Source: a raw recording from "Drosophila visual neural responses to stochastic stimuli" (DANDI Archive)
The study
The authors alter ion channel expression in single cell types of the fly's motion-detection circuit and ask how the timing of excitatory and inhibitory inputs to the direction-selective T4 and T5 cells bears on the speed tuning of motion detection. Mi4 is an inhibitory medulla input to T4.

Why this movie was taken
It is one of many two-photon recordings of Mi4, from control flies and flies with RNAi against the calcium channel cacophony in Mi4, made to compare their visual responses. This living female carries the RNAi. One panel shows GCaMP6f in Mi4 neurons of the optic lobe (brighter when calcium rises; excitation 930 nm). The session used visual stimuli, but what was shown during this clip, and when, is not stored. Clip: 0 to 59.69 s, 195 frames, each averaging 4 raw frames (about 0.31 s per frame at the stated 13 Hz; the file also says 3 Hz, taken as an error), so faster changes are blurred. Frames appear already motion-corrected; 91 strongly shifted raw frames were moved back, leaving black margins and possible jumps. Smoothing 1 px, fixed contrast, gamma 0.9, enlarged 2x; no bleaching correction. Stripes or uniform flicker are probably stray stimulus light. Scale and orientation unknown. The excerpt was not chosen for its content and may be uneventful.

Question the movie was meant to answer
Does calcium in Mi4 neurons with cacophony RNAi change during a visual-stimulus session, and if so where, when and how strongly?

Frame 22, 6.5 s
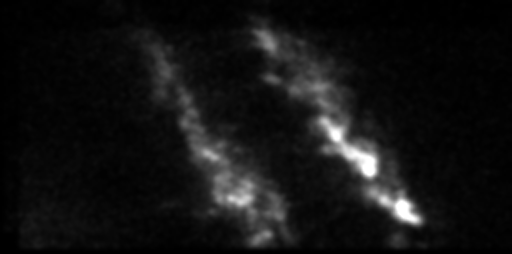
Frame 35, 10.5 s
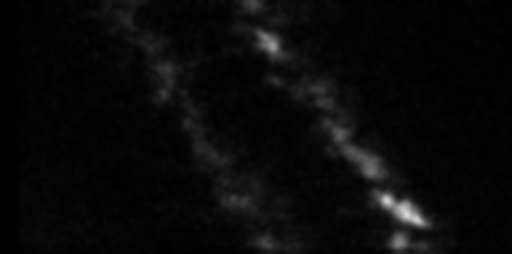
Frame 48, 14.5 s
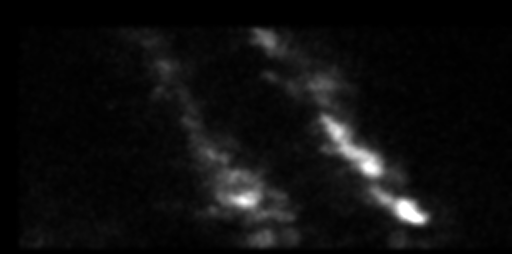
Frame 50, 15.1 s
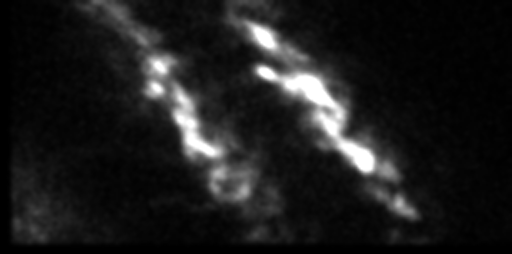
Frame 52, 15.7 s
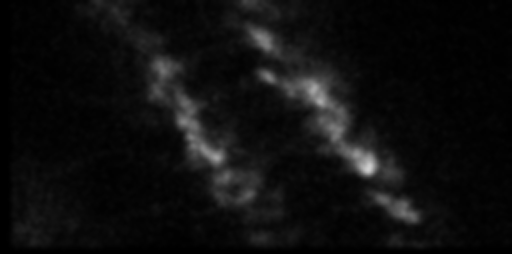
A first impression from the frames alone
Recurring broad Mi4 calcium surges about 8 to 11 s apart with no detectable display light. Seen: six surges (near 5.8, 15.1, 26.2, 37.2, 45.2 and 54.5 s) recruit both bands. Most saturate the middle arbors and decline within about 1 to 1.5 s. All occur before stripes and raised background appear at 56.0 s. Known: Mi4 is usually described as a slow, sustained light-increment interneuron. Inference: large synchronous transients in apparent darkness, in cells with RNAi against their presynaptic calcium channel, would be ongoing activity that the study design does not explain. They could come from shared upstream input, behavioural state, or altered excitability after cacophony loss. A display too dim to detect remains possible.

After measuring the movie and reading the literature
Two Mi4 column groups surge in turn
In one fly, all six bright calcium events before the screen lit up struck one group of Mi4 columns and then its neighbour about a second later, three times in each order, so they are not simultaneous surges; whether an unseen visual stimulus or the brain itself caused them could not be tested.

The cause could not be tested: the stimulus log is missing, the source paper could not be opened, and no other movie covers this stage of the session. What follows separates what is seen in one fly from what is guessed.

Mi4 neurons are inhibitory cells confined to single medulla columns, each looking at one point in space (PMC5435463). The first reader saw six broad, synchronous surges in apparent darkness in a fly with calcium-channel RNAi in these cells.

Six of six surges are real. Fluorescence rises about four to six-fold, whole-field light nearly as much, and local texture is preserved. The frame jumps that accompany them are mostly motion correction chasing a shifting bright patch: applied shifts follow brightness, net tissue position hardly does.

None of the six is synchronous. Each activates an upper and a lower group of columns 0.3 to 1.5 s apart, three upper-first and three lower-first. Both arbor bands agree six times out of six, on raw and registered frames. In the three upper-first surges the lower right column dims while the upper group peaks. Frame averaging cannot create or reverse such lags.

I first read this as a sweep. A finer test went against that: columns within the upper group rise almost together, with slight gradients pointing the opposite way in five of six events. Two groups in turn is the most that can be claimed.

A narrow visual stimulus, moving or stepped, remains the likeliest cause (about 45 per cent). These columns respond to screen light, and a bar giving under a tenth of the later light would usually go undetected, although full-field light is excluded. A four-second rhythm like the flashes in a control fly fits the timing loosely but fails a scan of periods. Against a stimulus stand the lack of any detected light and irregular spacing.

Spontaneous activity is close behind (about 38 per cent). A control fly, after its flashes ended, shows strong patchy Mi4 activity shifting among columns, so strong activity without detected light is not peculiar to the knockdown. That activity is much slower, however, and shows no paired surges. None of five other movies shows them, but four come from other, apparently display-on, stages.

The first reader's events stand; the synchrony does not; darkness and any role for the knockdown are untested. The log for raw frames 395 to 1453 would decide.

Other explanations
1. Spontaneous alternating activity of column groups in darkness, about 38%. FOR: no detected light, irregular spacing, block-like rise; control rec_15982858 has strong patchy activity that shifts among columns with no flash (3 to 6-fold). AGAINST: that activity is far slower and without paired surges (1 of 1 control); darkness not proven here.

2. Behavioural state or a global modulatory burst, about 8%. FOR: frame jumps accompany surges. AGAINST: the jumps largely vanish in net tissue position; a global burst should not alternate between groups. No behaviour record, so not excluded.

3. Cacophony loss as the sole cause, about 5%. AGAINST: 0 of 2 other knockdown movies show it (p99 1.35, 0.88), though at later stages; the control unlit stretch reaches 4.6. One fly each stage: genotype is untested.

4. Brain movement, focus or motion-correction artefact, about 4%. FOR: correction shifts track surges; pattern match to the median drops to 0.70-0.86 at peaks. AGAINST: whole-field sum rises 3.6 to 6-fold, contrast-normalised texture match is unchanged (0.72-0.77, typical 0.74), order holds on raw frames. No red reference, so small axial motion is not excluded.

5. Full-field flashes or stray light in the detector, under 1%: excluded above about 30% of later light.

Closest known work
Nearest opened: PMC5435463 (passages). Same: Mi4 is unicolumnar and an input to T4, which fits group-by-group activation in both bands. Differs: anatomy only, no activity. Left as new: six paired surges of two Mi4 column groups, in both orders, with no detected screen light, in one fly.
PMC8371135 (opened, passages): describes Mi4 as ON inhibition on T4's leading side; no such Mi4 activity in passages read.
PMC13211874 (opened, passages): behaviour to ON edges moving 0.75 s separated by darkness; names L5 as Mi4's main input; not Mi4 imaging.
PMC6823504 (opened, passages): 13 Hz receptive-field imaging method; no bar probe in passages read.
PMC9651947 (opened, passages): walking suppresses responses of some visual projection neurons; other cells.
PMC3012687 (abstract in a check, not opened): intrinsic fly brain activity in field potentials.
PMC9474608 (source; tried, not openable).
Strother 2018 is a lead from reference lists only, not found.

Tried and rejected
Smooth sweep: my first reading, narrowed to a two-group sequence because half-rise times step between blocks and run slightly the other way inside the upper block in 5 of 6 events. Centroid slopes in the right band contradict the order in 2 of 6 events, probably from slow tails. Brain motion as cause: margins track surges, net position does not. First registration failed on a function argument, redone. Intensity registration is biased by which columns are lit, so texture-based registration and raw frames were used. Period scan 3-12 s: no better than random (p 0.65 midpoints, 0.87 onsets); 4 s alone p 0.033 and 0.070. Roughly 10 s rhythms in rec_15982866 and rec_15982889 are low-amplitude and regular, not the same event. Lower-column dip in the three lower-first events is decay and not counted.

